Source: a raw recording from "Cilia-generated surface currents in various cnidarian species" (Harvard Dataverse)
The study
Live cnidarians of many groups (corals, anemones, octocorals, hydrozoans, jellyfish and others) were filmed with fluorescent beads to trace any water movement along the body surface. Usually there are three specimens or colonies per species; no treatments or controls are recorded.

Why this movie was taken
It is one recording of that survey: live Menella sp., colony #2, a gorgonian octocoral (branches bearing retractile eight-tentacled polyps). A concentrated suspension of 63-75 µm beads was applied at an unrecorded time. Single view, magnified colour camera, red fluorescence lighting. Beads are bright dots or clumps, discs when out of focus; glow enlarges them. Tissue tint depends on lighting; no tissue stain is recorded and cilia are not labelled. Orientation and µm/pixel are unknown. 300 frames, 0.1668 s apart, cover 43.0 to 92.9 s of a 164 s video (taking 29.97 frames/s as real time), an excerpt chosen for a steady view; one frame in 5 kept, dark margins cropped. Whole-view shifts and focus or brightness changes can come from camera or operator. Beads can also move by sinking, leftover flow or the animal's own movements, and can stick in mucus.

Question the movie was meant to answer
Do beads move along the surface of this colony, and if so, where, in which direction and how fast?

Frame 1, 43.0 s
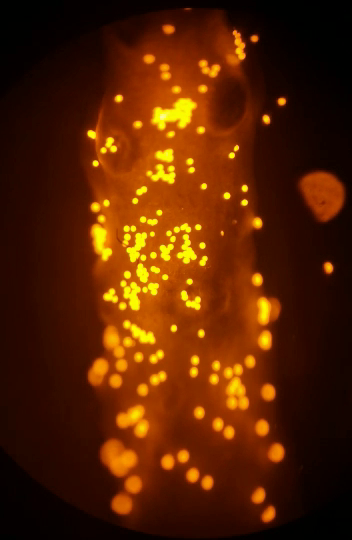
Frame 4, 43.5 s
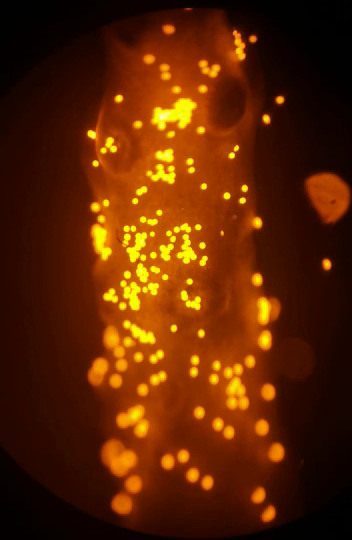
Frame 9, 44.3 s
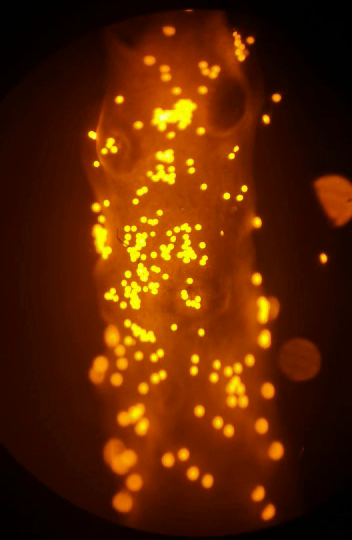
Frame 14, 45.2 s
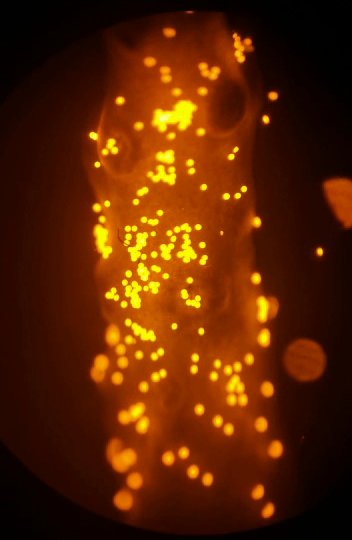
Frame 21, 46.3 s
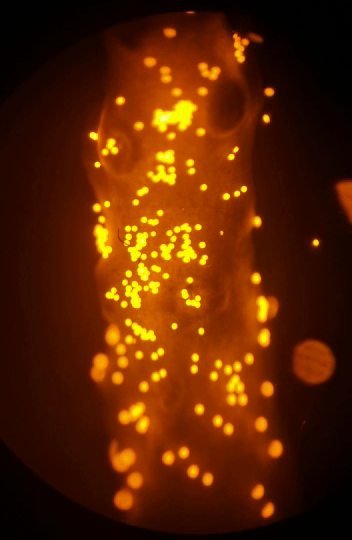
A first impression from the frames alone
The opposed flow layers may be one overturning roll, and bead blur may show which way beads move in depth. Frames: the first free bead (about 43-60 s) and the newcomer (about 59-83 s) each go from blurred to sharp to blurred again while moving inward. Each turns outward only after passing through focus. Before focus the images are elongated mainly along the branch, like the blurred beads on the curved margin; near and just after focus the elongation runs mainly across it. The slow margin bead is blurred while it drifts out (about 55-66 s) and sharper once it returns (from about 70 s). The big discs move outward. Inference: lens astigmatism may encode the side of focus. Margin beads should lie farther from the objective than crest beads, so these beads may be moving toward the objective beside the branch and then leaving in an upper outward limb. The two layers would then be one roll. Cilia, leftover stirring, or convection from lamp-warmed tissue could drive it. The projected speeds would then be underestimates.

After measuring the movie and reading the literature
Two beads cross focus, then turn outward
Two beads drifting in toward a sea-fan branch passed through the plane of focus and then turned away, probably while rising, but the large blurred beads also moving away lie on the other side of focus or show no sign of joining them, so a single rolling loop is not supported.

The first reader saw two free beads drift in toward a Menella branch, sharpen, blur again and only then turn away, and proposed one overturning roll that also carries the large blurred discs outward.

For those two beads the events are real. The first is sharpest near frame 31 and turns at frame 97; the newcomer is sharpest near frame 142 and turns at frame 189. Stuck beads change by at most 1.4 px, so focus drift is not the cause. But a third reversing bead, at the top of the flank, turns before its sharpest frames and its stretch changes in the opposite order. The rule therefore holds for 2 of 3 reversing beads, and in neither sister movie.

Does blur shape tell depth direction? In part. The first bead is stretched along the branch before focus (+0.22) and across it around focus (-0.15), and stuck beads on the lower branch and upper branch show the same two signs. The strong later elongation is a different effect: vignetting, which flattens blurred images far from the field centre whichever side of focus they are on. After focus both beads are clearly cut on the outer side (skew -0.06 to -0.11 at all thresholds); the opposite cut before focus is weak and depends on threshold.

Which side is up remains an inference, about 70% for movement toward the objective. It rests on branch curvature, on stuck beads, and by eye on two colony-3 beads that later pass behind a tentacle. My earlier numerical checks in the sister movies turned out to be touching bead pairs and are withdrawn.

The single roll is not supported. The one disc with a clear cut (A, +0.14) is cut opposite to the departing beads; the other three have near-zero skew with a visible flat left edge, and the three measured discs keep their size. Outward motion may occur both below and above an inward layer, but two turning events are too few to establish layers, and the slow and first beads disagree about motion at similar far-side blur.

The other colonies show opposed motion without a common rule, as expected if the water had not fully settled or was weakly convecting. The cause is untested. The nearest paper opened, the source PMC13111671, reports no surface currents in Menella and does not describe this in the passages read. What remains is a small caution: free beads near this branch changed depth, so image-plane speeds can underestimate true speed, by an unmeasured amount.

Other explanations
1. Beads changing depth steadily (buoyant or sinking) through unrelated horizontal layers, about 22%. For: nearly steady blur slope in the two beads (0.22 px/frame, R2 0.88 and 0.98). Against: the slow bead's slope is far smaller (0.034) and beads in colony 1 both sharpen and blur. The reader's own refuting condition (simple sinking) is unlikely if the far-to-near sign is right, but that sign is about 70%.
2. Shape is only field position: not the whole story. Late elongation is mostly vignetting, whichever side of focus; but the first bead changes stretch from +0.22 to -0.15 over a small field change (131 to 123 px from centre).
3. One roll joining beads and discs, as proposed, about 6%. Against: disc A's opposite cut and constant disc size. Weakness of this argument: only 1 of 4 discs has a clear skew.
4. Local flow around the tissue bump at the flank turning beads in the image plane, with depth change incidental, about 8%. For: the third bead turns there without the focus order. Not testable here.
5. Ciliary drive, about 4%: the source paper reports no surface currents in Menella and no surface cilia in six other octocorals, Menella not among those stained.
6. Oblique viewing: a steady depth change cannot reverse sideways motion.
7. Focus drift or camera motion: too small.

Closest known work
Nearest opened: PMC13111671 (passages): same dataset and genus, concludes no surface current; does not describe free-bead overturning or blur. PMC13319206 (opened, passages): ciliary vortices and upward flow in black corals; turning water, but ciliated hexacorals with micro-PIV. PMC7200650 (abstract only): ciliary vortices over Porites with cilia arrest. PMC11501887 and PMC3104330 (abstracts only): depth from defocused or multi-focal images, calibrated. Left as new: only that two free beads in this recording cross focus before turning outward. Depth from blur shape and convection in open dishes are established knowledge; searches on both were brief.

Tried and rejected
Absolute focus side from skew in the sister movies: withdrawn, bead pairs were touching; a numerical repeat on the separated colony-3 beads returned no usable segmentation. Elongation angle alone: confounded by vignetting and the crop edge at x=352. Disc shrinkage: vanished with the uncut chord. Stationary-bead skew: mostly within +/-0.05, too weak. Automatic tracks swapped identity or merged where beads met (f104-116 and about f165-180), and slow-bead shape before f51 and after f253 is unusable. Projection and excerpting: frames are single images, one in 5 kept, motion below 3 px per frame, so neither averaging nor subsampling made the reversals; the single view does hide depth, and cropping hides the newcomer's early path. Red saturation and glow enlarge in-focus beads, so small diameters are upper limits.

